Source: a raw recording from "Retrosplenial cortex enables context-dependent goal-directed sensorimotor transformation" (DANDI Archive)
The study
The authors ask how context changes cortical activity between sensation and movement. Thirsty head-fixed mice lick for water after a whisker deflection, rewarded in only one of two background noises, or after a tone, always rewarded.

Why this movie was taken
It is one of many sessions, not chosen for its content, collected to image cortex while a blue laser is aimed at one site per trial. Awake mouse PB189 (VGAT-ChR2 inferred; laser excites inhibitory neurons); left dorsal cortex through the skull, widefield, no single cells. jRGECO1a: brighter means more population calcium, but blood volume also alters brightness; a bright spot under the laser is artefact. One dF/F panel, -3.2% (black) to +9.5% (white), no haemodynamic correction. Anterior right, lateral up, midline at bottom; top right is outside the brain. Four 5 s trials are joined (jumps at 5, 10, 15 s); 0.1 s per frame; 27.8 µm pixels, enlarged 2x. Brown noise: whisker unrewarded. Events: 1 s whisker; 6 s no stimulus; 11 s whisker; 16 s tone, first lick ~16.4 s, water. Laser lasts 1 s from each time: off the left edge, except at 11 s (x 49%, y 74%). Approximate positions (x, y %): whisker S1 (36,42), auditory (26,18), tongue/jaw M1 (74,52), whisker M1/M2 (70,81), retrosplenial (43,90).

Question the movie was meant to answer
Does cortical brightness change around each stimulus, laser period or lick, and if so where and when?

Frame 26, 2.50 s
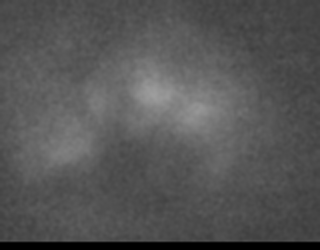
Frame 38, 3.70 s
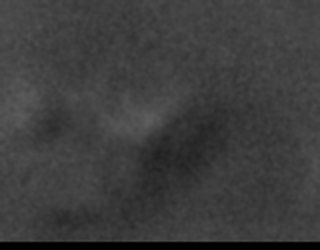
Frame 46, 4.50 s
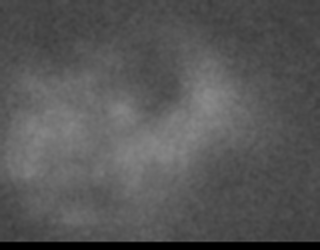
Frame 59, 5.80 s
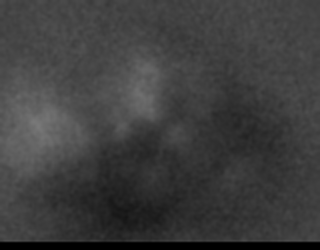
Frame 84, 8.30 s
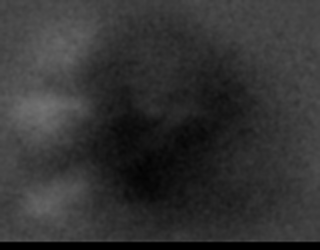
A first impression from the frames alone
A bright focus is followed within about 0.3–0.9 s by a quiet core at nearly the same place, twice inside an active ring or arc. Frames: the site is bright at 2.5 s, dark at 2.8 s and the hollow of a ring at 3.4 s. A focus at 10.2 s is followed by a dark core inside an arc at 10.8 s. The focus at 7.9 s is followed by a low at 8.3 s without a ring. Inference: local adaptation or strong recruited inhibition may leave the ignition site refractory while surrounding cortex fires, as with an outward wave. Alternatives: surround fields taking turns, movement of different face parts, or chance alignment.

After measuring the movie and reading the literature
Bright-spot-then-ring sequence occurs at chance level
A patch of probable face cortex in an awake mouse flashes and is once clearly ringed by activity, but across six recordings we found no evidence that such flashes lead to a dark centre inside an active ring more often than they follow one.

Two tests that the idea needs could not be done: linking the flashes to facial movement (no face video), and following a fast outward wave (0.1 s frames). The tests that could be run came out against the proposed sequence, apart from a weak dip described below.

Cortex is never still between stimuli. In this mouse a spot in probable face S1 flashes repeatedly, and the first reader saw its flash followed by a quiet core within active tissue. The frames exist: a focus at 2.5 s and a complete ring at the same place at 3.4 s. Of the three events quoted, only this one gives a clear ring. At 8.3 s the surround was lower than the core, and at 10.8 s the hollow was shallow and above baseline.

Even the clear event does not look refractory. The spot flashed at 2.3 and again at 2.5 s. After a low shared with a nearly silent surround, both rose together; the core fell first, leaving the ring. Tissue farther out peaked a frame earlier than the centre. The third event's later outward centroid points the other way.

Counting decides the matter as far as these clips allow. Across five calcium movies, 12 of 49 hot-spot foci led to a dark core in an active surround, but 13 of 49 followed one; in clean trials 5 and 6 of 22. The 43 foci of the main movie's clean trials showed no average dip, in a test that found weak planted sequences in 83% of runs. Rings numbered 9 against 8.7 expected. The surround-rise test had only 23-57% power, so its null result means little alone.

Some measurements lean towards the reader. Pooled hot-spot foci showed a small late dip, -0.07 (-0.02 to 0.09), negative in all five movies but mainly from one with licking and laser. In clean trials the dip is within chance, although the post-minus-pre minimum is low, because the spot was already raised before its peak. No surround rise accompanied this. A local fall faster than the rise is possible; an active ring around it is not shown.

The favoured account is that neighbouring patches fluctuate mostly together and the hot spot sometimes drops out first. That it is face cortex and that movement drives it are inferences. Five-frame averaging may blur fast spread, and baseline subtraction may deepen shallow hollows, but neither creates the clear ring's rise and fall; movement is not wholly excluded.

The source passages searched do not discuss such events. The nearest opened paper, PMC4521781, shows evoked focus-then-suppression in anaesthetised V1 within tens of milliseconds. Nothing new beyond it is established here.

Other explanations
1. Slow local refractoriness, adaptation or recruited inhibition after a focus, with surround active: about 8%. For: event 1; small pooled late dip. Against: core flashes again 0.2 s after the first and rises with the surround before the ring; sequence 12 v 13 of 49; no main-movie average dip. A dip alone, without surround activity, is less excluded (perhaps 15%); it may simply be faster fall than rise.
2. Outward wave: not testable at 0.1 s per frame if fast (tens of ms across 1-2 mm); slow version contradicted in event 1 and weakly favoured in event 3.
3. Successive movement of face parts: a plausible driver of the favoured explanation; untested.
4. Blood volume, brain movement or vessel artefact: about 5%. Single-frame jumps of nearly 5% (7.8-7.9 s) are too fast for blood, but speed does not exclude movement. tdTomato SD is 0.49 against 0.90-2.24 in calcium movies. Against: in tdTomato, 7 foci gave late centre-minus-surround +0.13 (-0.10 to 0.11) and surround +0.26 (-0.14 to 0.23), so the control is not wholly flat; this is no dip.
5. Laser rebound: event 1 begins just after an off-brain laser/whisker trial period; not excluded for that event.
6. Processing: averaging five raw frames could blur fast waves and merge successive states. Subtracting each pixel's 25th percentile can add a fixed offset, relevant to the shallow 10.8 s hollow but not to changes in time. Tests used per-trial medians. The 5 s joins lie outside the three events and were never crossed in cut-trial tests. Clipping is 0.3% low and 0.05% high.

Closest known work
Nearest opened: PMC4521781 (passages). In anaesthetised mouse V1 a current pulse evokes a VSD focus, spread, then GABA-A-dependent suppression with a C-shaped border around a low area that includes the stimulated site. Same: focus followed by a hollow. Differs: evoked, averaged, V1, tens of ms. Left as new here: nothing demonstrated; a slow spontaneous version in awake face cortex is not supported.
PMC5328594 (passages opened): recurring spontaneous mesoscale motifs in anaesthetised and awake mice; spike-triggered maps, no focus-to-hollow test seen.
PMC8385384 (passages opened): optical-flow portraits of spontaneous activity, including adult movement bouts; its rings are drawn ridges.
PMC5550430, PMC11136495: abstracts listed only, not opened.

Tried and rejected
First triggered-average script returned no output; rerun at half resolution.
Main-movie site test including the laser trial: post-minus-pre minimum -0.24 (-0.17 to 0.26), 13 foci; outside range but laser-confounded, and -0.10 (-0.21 to 0.24) with 10 foci without it.
Other deviations, all reported: rec_16214012 site late dip -0.33 (-0.13 to 0.16) with surround post-minus-pre +0.97 (-0.61 to 0.89); rec_16214122 core and surround both low after foci, -0.11 (0.26 to 1.25) and -0.27 (0.04 to 0.94), without a centre dip; rec_16214136 pre-focus centre value low, 0.05 (0.07 to 0.19). Away from the site, all-trial post counts were below surrogates, 14 of 205 (0.07; 0.11-0.19), and clean surround change marginally low, -0.16 (-0.15 to 0.44). Many comparisons were made without correction.
Power: the dip test detected weak planted sequences (amp 1) in 83% and stronger ones (amp 1.5 and above) in all of 30 runs; the surround-rise test detected only 23-57%, so absence of a surround rise is weak evidence. Rare sequences and those limited to the site remain less well tested.
The ring detector also accepts laser and vascular patterns. Optical flow was not run.

